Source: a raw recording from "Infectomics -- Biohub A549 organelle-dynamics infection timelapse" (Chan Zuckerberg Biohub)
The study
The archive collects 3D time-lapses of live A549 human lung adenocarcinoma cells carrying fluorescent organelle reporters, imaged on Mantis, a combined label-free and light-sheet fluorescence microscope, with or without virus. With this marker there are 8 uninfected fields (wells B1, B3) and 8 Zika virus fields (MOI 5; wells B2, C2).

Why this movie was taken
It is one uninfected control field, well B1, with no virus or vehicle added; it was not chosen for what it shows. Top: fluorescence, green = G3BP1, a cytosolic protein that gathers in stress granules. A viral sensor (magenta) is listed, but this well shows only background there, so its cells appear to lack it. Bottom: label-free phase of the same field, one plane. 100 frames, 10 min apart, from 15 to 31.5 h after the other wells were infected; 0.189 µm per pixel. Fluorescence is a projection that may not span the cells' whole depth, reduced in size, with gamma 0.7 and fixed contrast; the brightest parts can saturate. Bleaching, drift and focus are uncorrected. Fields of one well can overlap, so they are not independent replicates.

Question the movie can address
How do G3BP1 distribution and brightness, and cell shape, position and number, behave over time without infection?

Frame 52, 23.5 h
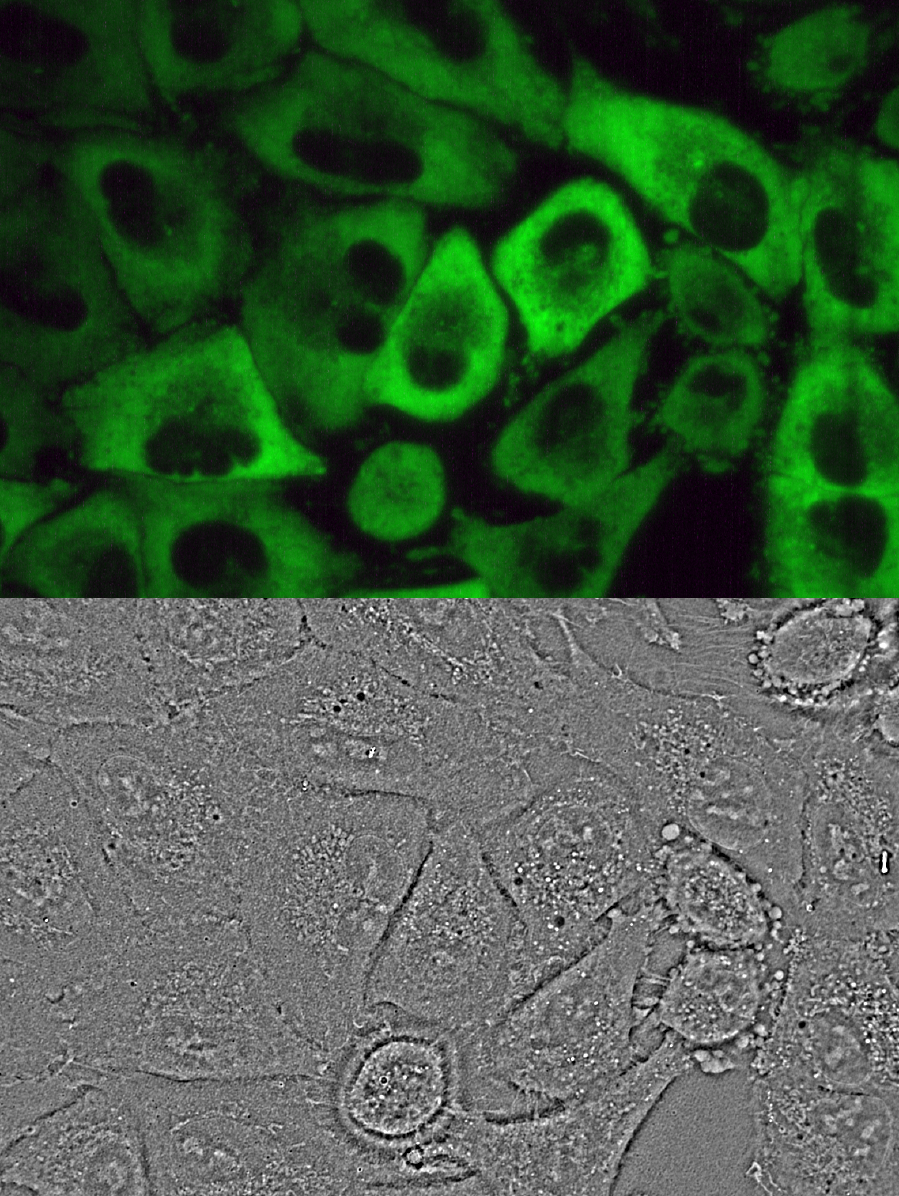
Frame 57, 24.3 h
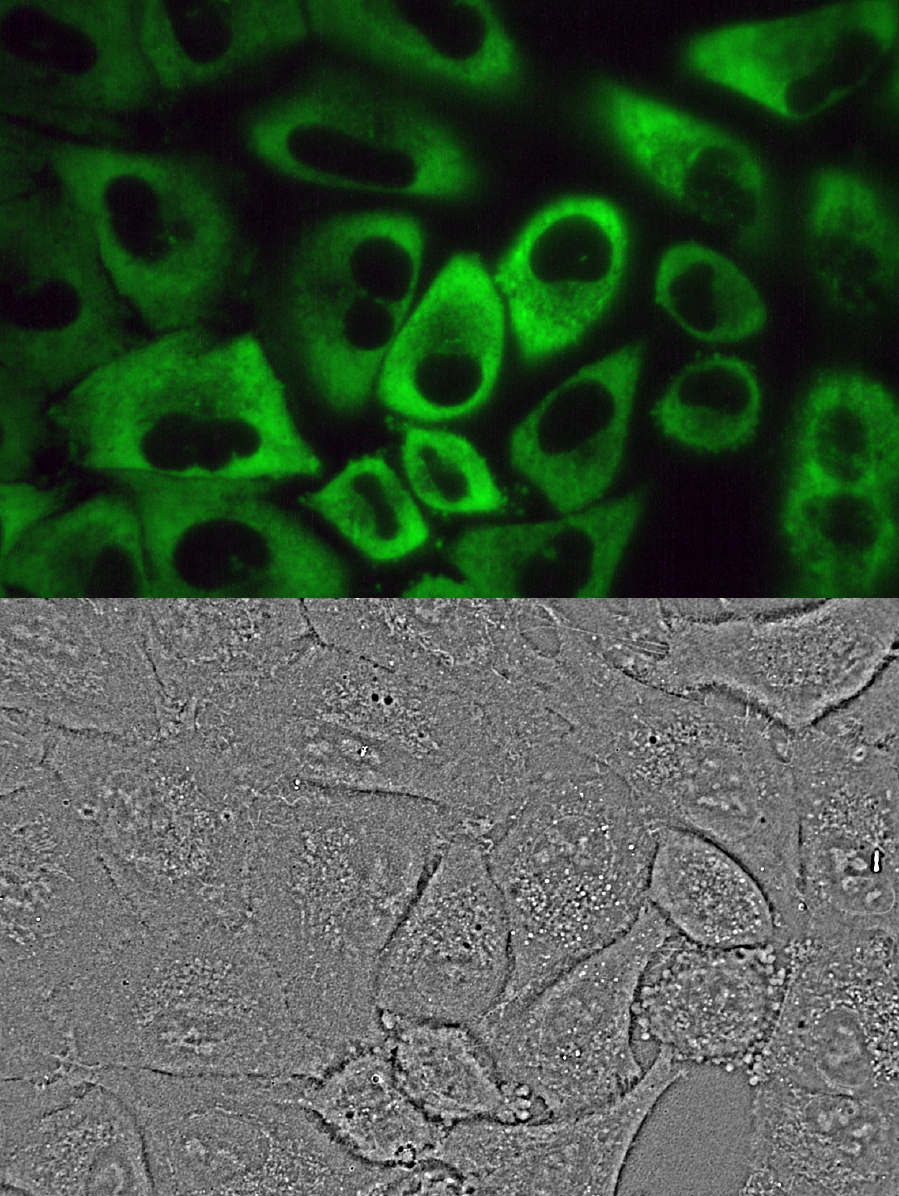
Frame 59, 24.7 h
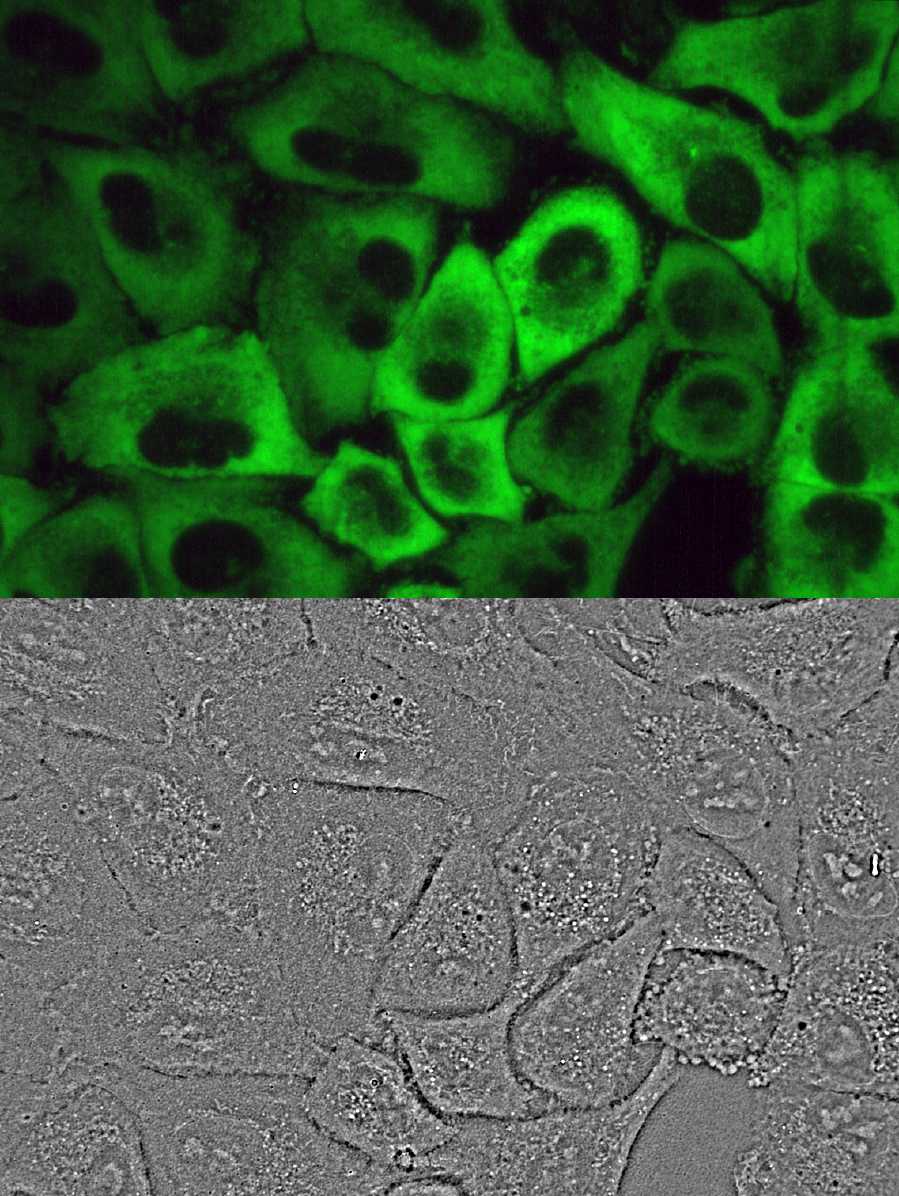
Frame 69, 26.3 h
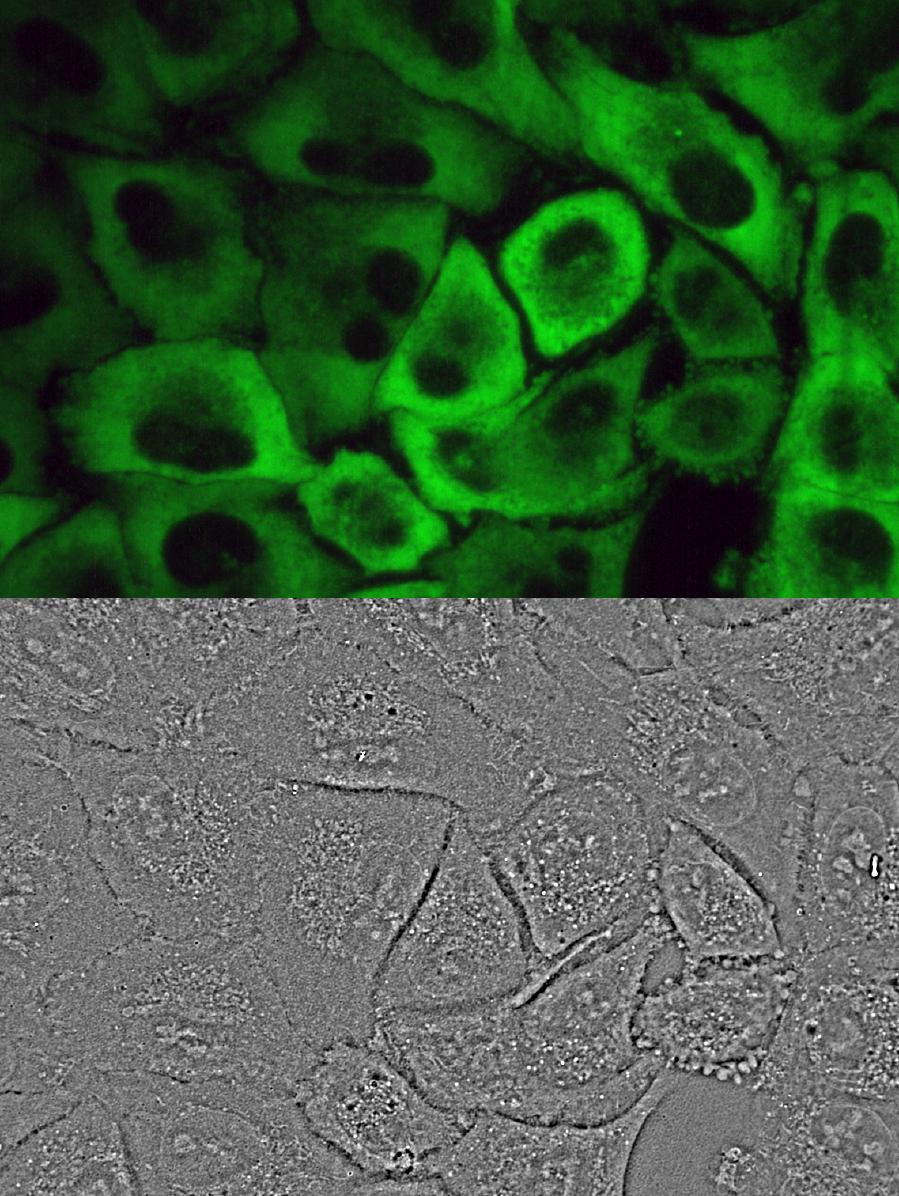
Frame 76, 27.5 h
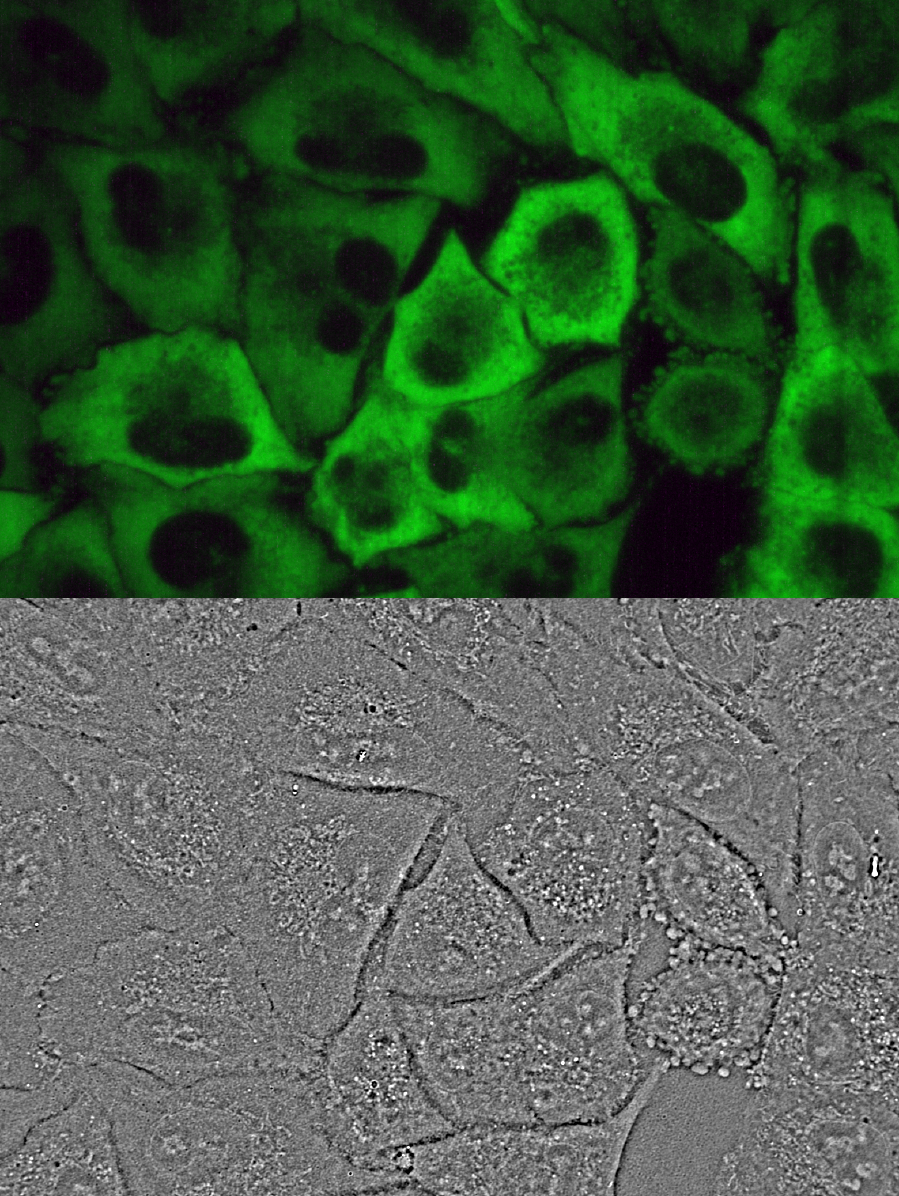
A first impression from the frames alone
Branched G3BP1-poor bars in mitosis, two simple daughter nuclei, then renewed lobing. Seen: three rounded G3BP1-poor compartments persist for about 8 h and fill with G3BP1 as the cell rounds. Branched G3BP1-poor bars were noted in the sphere at 23.7 h. Two daughters each show one elongated nuclear area at 24.3 h, and multipart outlines return later (24.5-24.7 h in one, about 26.8 h in the other). Inference: mitosis may gather separate chromatin into common plates while the condition that makes nuclei lobe is inherited. The upper-right cell, noted with two compartments before and after its division, hints at the same. No chromatin marker proves any of this.

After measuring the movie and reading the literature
Lobed nucleus divides ordinarily; lobing not shown heritable
An uninfected lung cancer cell with a three-part nucleus divided into two cells whose nuclei became lobed again, but in two other families of cells a mother with one compact nucleus also gave lobed daughters, so the movie does not show that the shape is inherited.

What could not be tested comes first: without a chromatin label or the 3D stack, the movie cannot say whether the mother had three nuclei or one lobed nucleus, nor why its daughters lobed.

What is seen is one uninfected A549 cell with three round G3BP1-poor discs from 15.2 to 23.3 h. It rounds at 23.5 h, the discs fill with G3BP1, and ragged dark bars stand out at 23.7 h. They are no longer separable from texture at 23.8 h. At 24.0-24.2 h two daughters hold one bar each.

The frame at 24.3 h, on which the first reader leaned, is a focus or projection anomaly present in 5 of 5 movies, but the preceding frames show the bars too. At one threshold the mother's discs join in 9 of 10 sampled frames and stay apart in one, partly through perinuclear shadow, so the test is indecisive. The right daughter has two lobes at 24.5 h, is smooth by 25.5-25.8 h and later has a central bright spot. The left is C-shaped, then more compact, then multipart to the end.

The bars are ordinary. Once the envelope opens, a cytosolic protein fills the nuclear space and chromosomes appear as negative images; five other dividing cells show similar shadows. Of ten divisions viewed, five show a bar or bean in both daughters at exit, three in one daughter, and two are unresolved.

Inheritance is not supported, but it is not refuted. Three of six daughters of compact mothers became clearly lobed or gained a separate part, so a lobed mother is not required. Four of four daughters of the two lobed mothers did so. That leans weakly towards lineage, was scored by eye and unblinded, and is too few to decide. The two compact mothers used as counterexamples were themselves slightly indented or, in one frame just before division, two-lobed.

Projection matters throughout: a partial-depth projection can join or split lobes, and changing focus alters outlines. It is unlikely to create discs stable for eight hours.

The best account is nuclear reassembly into bent or lobed shapes with partial relaxation in G1; the role of the spindle pole is inference. Lobed or bent nuclei arising at mitotic exit are published in perturbed HeLa cells (PMC4350100; PMC12669695). What remains here is one more example in untreated cells. The record has no paper and says nothing of nuclear shape.

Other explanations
These overlap, so the figures need not sum to 100. 
(a) Three separate nuclei whose chromosomes join one plate: about 15-20%. For: the discs look separate for 8 h and frame 10 keeps one apart. Against: joined at threshold in 9 of 10 frames, though partly through shadow. Untested without chromatin label or the 3D stack. 
(b) A lobing tendency passed down the lineage: about 12%. For: 4 of 4 daughters of lobed mothers lobe; the left daughter is still multipart at 31.5 h. Against: 3 of 6 daughters of compact mothers lobe, and the right daughter is smooth at frames 64-66. 
(c) Focus, projection depth or overlying cytoplasm: about 10% as the whole account, but it surely shapes the dim patch, the bridges and frame 57. Stable discs over 8 h argue against it as the sole cause. 
(d) Multipolar or failed division: about 3%; two daughters with one bar each, but lagging chromatin could be missed.

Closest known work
PMC4350100 (nearest; opened in passages): in HeLa with YB-1 knocked down, lobulated nuclei assemble at telophase/G1, and thymidine arrest or low nocodazole largely prevents them. Same: lobing arises on mitotic exit. Differs: a perturbation, labelled envelope and microtubules. 
PMC12669695 (opened in passages): Aurora A inhibition in HeLa bends segregated chromosome sets around NuMA-rich poles and lowers nuclear solidity. Same: bar to bent shape. Differs: induced, with chromatin and lamin labels; that mechanism is untested here. 
PMC10308086 (opened in passages): nuclear shapes come from cumulative deformation after mitosis, starting round; these nuclei do not all start round. 
PMC6505630 (abstract only): fate of micronuclear chromosomes at the next mitosis. PMC10822581 (abstract only): toroidal nuclei as an instability marker. PMC2737149 (abstract only): NFAT5 excluded from mitotic chromatin. 
What is left as new: only another example, in untreated A549 seen through G3BP1 exclusion; no new principle.

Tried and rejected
No calls remained for further tests. Not run: blinded scoring of all divisions, Zika fields, 3D stack (not available). 
A looser segmentation took in the perinuclear shadow and was discarded. The stricter one fails where cell gaps are included (second B1 field, right daughter frames 33-36, left daughter frame 50) and where crops clip lobes; those frames were judged by eye only. 
Dropped as weak: the two-lobed B3 mother's right daughter turning smooth at frame 50 (0.94), because it was not followed frame by frame between 40 and 50 beside a similar bright neighbour; and the upper-right cell's 'two compartments before', because its mother is at normal focus only in frame 2. One daughter of that cell is smooth at frame 18 (0.97), but its mother cannot be classed. 
Sphere values at frame 4 (upper-right cell) and B3 frame 34 are contaminated by non-cell pixels in the outer zone. Phase did not resolve envelopes. The automatic mitosis finder missed most divisions.

